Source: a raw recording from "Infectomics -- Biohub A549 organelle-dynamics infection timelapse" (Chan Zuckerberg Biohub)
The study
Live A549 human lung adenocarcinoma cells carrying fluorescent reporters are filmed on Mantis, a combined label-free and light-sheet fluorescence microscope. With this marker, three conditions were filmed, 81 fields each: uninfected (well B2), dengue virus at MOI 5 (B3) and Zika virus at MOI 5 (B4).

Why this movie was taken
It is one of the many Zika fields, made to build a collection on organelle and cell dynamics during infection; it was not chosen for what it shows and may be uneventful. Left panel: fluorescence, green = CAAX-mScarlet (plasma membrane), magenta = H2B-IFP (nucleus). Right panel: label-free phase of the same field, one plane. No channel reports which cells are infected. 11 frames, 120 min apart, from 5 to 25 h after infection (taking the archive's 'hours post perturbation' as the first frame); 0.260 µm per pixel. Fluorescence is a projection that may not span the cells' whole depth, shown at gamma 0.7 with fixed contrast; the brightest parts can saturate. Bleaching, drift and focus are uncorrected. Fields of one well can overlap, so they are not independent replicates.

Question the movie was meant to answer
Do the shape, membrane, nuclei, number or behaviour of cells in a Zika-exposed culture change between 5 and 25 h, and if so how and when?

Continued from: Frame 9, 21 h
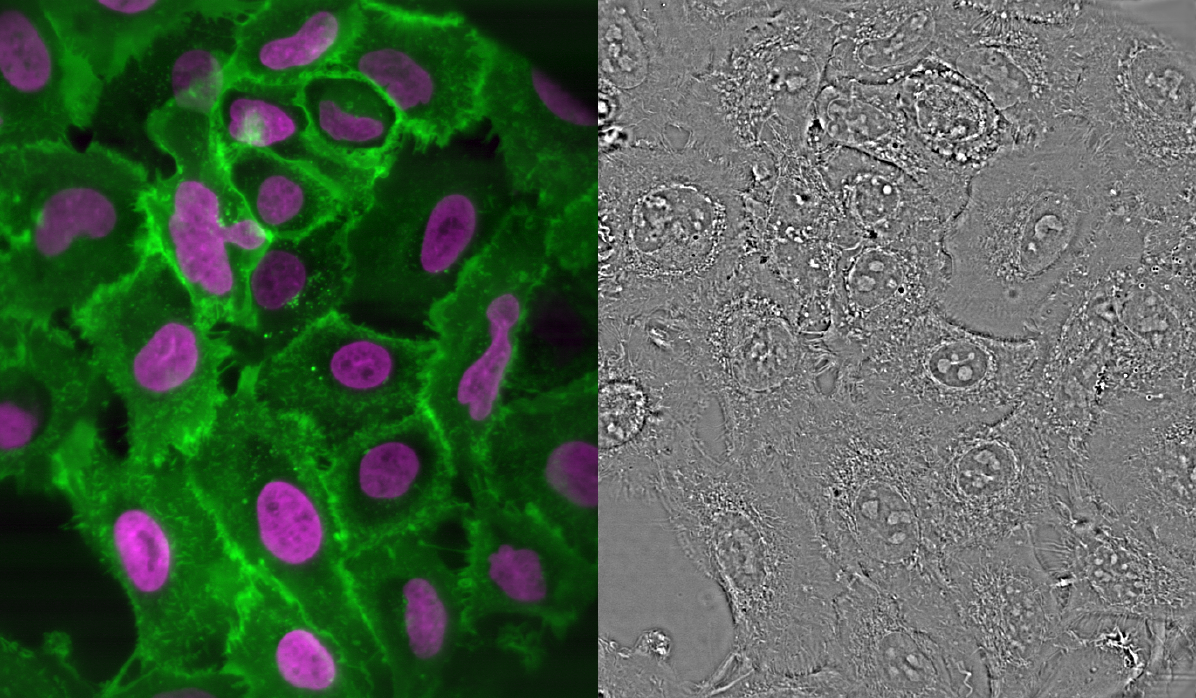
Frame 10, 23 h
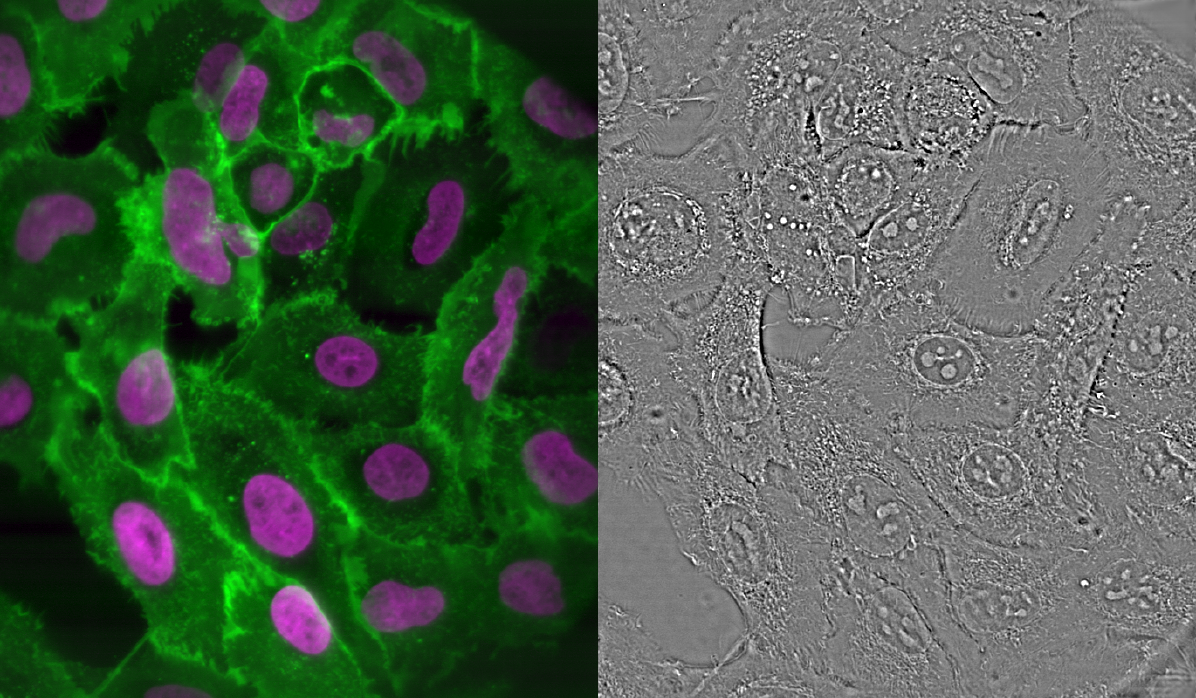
The layer is reopening gaps as cells pull apart, which partly reverses the closure seen at 21 h. Below the central cell, the neighbour has narrowed along a straight, phase-ridged edge, with its nucleus pressed close against it. The central cell has drawn back from the same space, leaving thin strands, so actomyosin tension has probably overcome weak contacts. The central cell keeps its necked nuclear bud. The weak-H2B nucleus has elongated against the small round-nucleus cell, and the CAAX puncta have travelled with it, supporting a perinuclear membrane pool.

In the upper cluster, the crescent-nucleus cell stays compact and granular, with a more irregular nucleus and CAAX-bright internal patches. Stress, membrane uptake or overlying folds could explain this, but it has not broken up. The left-hand notched nucleus is stable.

At lower right, both nuclei are smoother, and the CAAX ridge and gaps that separated their cells have gone, leaving one continuous sheet between them. If they are sisters, their cytokinesis may be regressing; overlap of two thin cells could look the same. The refractile material there has gone, favouring debris over death. No clear Zika effect is visible.

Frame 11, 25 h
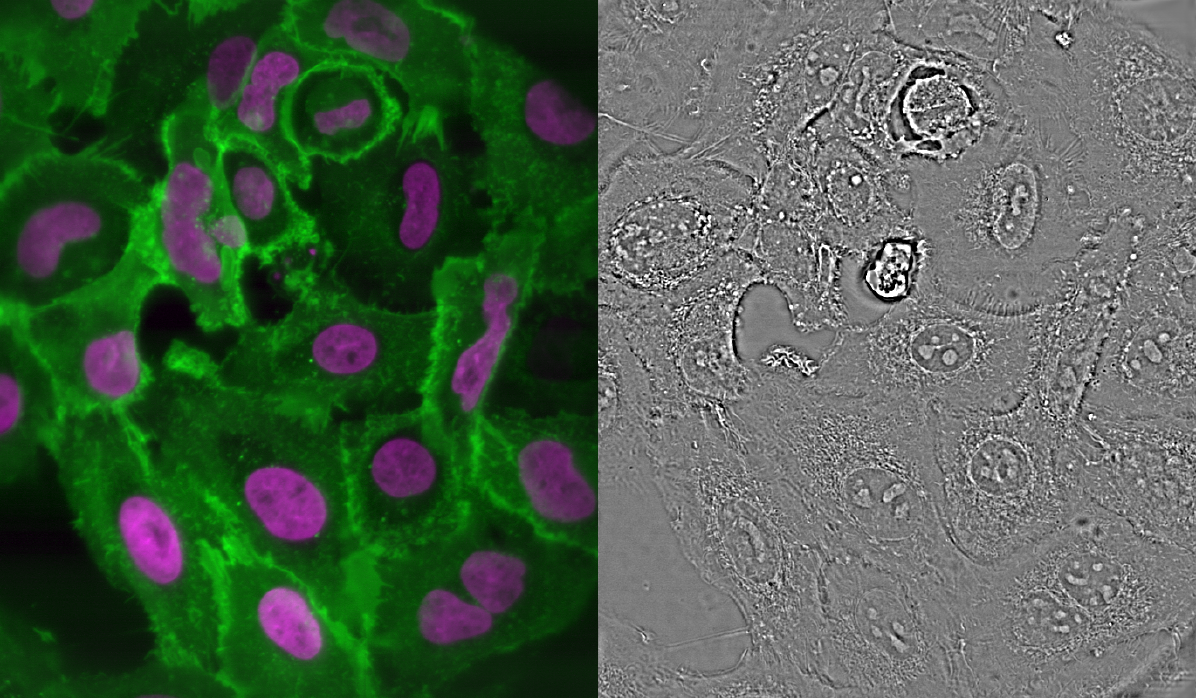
The clearest cell death now appears: the weak-H2B cell has probably undergone apoptosis. Its nucleus is gone, leaving small H2B fragments and CAAX-rich debris beneath a compact, strongly refractile body, as expected when chromatin breaks up and the cell shrinks off its adhesions. Its loss reopens the gap beside the central cell, whose bud persists. In other work Zika-induced apoptosis lags behind virus production (PMC6912272), and one unmarked death cannot be assigned to the virus.

The crescent-nucleus cell has rounded to nearly 20 µm, with its H2B in a bar about 15 µm long that phase also shows across the middle. This is probably a metaphase plate seen edge-on, so stress looks less likely than at 23 h, although the H2B is not unusually bright and entry into mitosis was not caught. A daughter born by 17 h would hardly divide again so soon, since A549 cycles usually last about a day. If this is metaphase, it was more likely the notched cell of 15 h, still undivided at 17 h.

At lower right, the two nuclei now abut within one granular perinuclear zone with no CAAX boundary, suggesting one binucleate cell, perhaps from incomplete cytokinesis, though fusion or overlap is possible.

Most other cells remain spread, so this field shows no general cytopathic change by 25 h.

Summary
A549 epithelial cells spread, crawl, pull on their neighbours and divide, so the layer is constantly remodelled. CAAX-mScarlet shows this as membrane ruffles, folds and stretched contacts, and H2B-IFP as moving and deforming nuclei. Any Zika replication is unlabelled.

From 5 to 11 h, two compact, folded cells flattened and joined the layer, so they were probably slow to spread rather than dying. From 11 to 15 h, a spindle-shaped cell crossed a gap, lost its trailing tail and broadened. Paired irregular nuclei suggest a division by 19 h and perhaps another by 21 h at lower right; a compact pair at 17 h is less certain. No mitosis was caught then. By 21 h spreading had nearly closed the central gaps, and contraction reopened some at 23 h.

A cell at the field's edge probably died by 17 h, leaving H2B specks under a blebbed, refractile body. At 25 h the weak-H2B cell had probably died by apoptosis, leaving H2B fragments and a refractile body. The crescent-nucleus cell had rounded with its H2B in a central bar, probably a metaphase plate. Most other cells remained spread.

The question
This movie answers the question only partly. It describes the culture but cannot attribute any change to Zika. Shape, membrane and position changed throughout, as expected of motile A549 cells (compare 5, 11, 15 and 21 h). Several nuclei were lobed or notched, but irregular nuclei were already present at 5 h, probably including the later clover-shaped one. About twenty nuclei were in view at both ends, and because cells entered and left, this does not measure growth. The probable deaths fall at 17 and 25 h, and the clearest mitotic figure at 25 h. No general cytopathic effect is visible by then.

Other fields hint at a difference. From 21 to 25 h, strongly refractile areas, which include living compact cells as well as corpses, numbered 2 to 7 per frame in three Zika fields and 0 to 3 in three uninfected fields. Each condition is one well and fields can overlap, so this is a lead rather than a result. Later damage, or infection without visible damage, remains possible; replicate wells and an infection marker are needed.

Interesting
1. The central cell apparently kept a nuclear bud from 5 to 25 h, with a neck visible at 21 h. It could be a stable nuclear protrusion, perhaps from an earlier segregation error. Persistence is fairly certain, the cause is not. Lamin staining, z-stacks and DNA FISH would test continuity and content.

2. Some notched nuclei appear late: the left-hand cell's nucleus is kidney-shaped at 21 and 25 h, and a flat cell's oval nucleus is bean-shaped at 25 h. In other work Zika replication vesicles gather on one side of the nucleus in most infected A549 cells by 24 h (PMC13288479) and might press on it, but crowding or tension could too, and uninfected fields also contain kidney-shaped and bilobed nuclei. Confidence in a viral cause is low. Staining for NS3 or dsRNA, with blinded nuclear scoring against uninfected wells, would test it.

3. At lower right, two nuclei whose cells were divided by a CAAX ridge at 21 h shared a continuous sheet at 23 h and abut at 25 h without a CAAX boundary. Regressing cytokinesis or fusion could make one binucleate cell, but overlap remains possible; confidence is moderate. Imaging every few minutes in three dimensions, plus mixing differently labelled cells, would separate these.

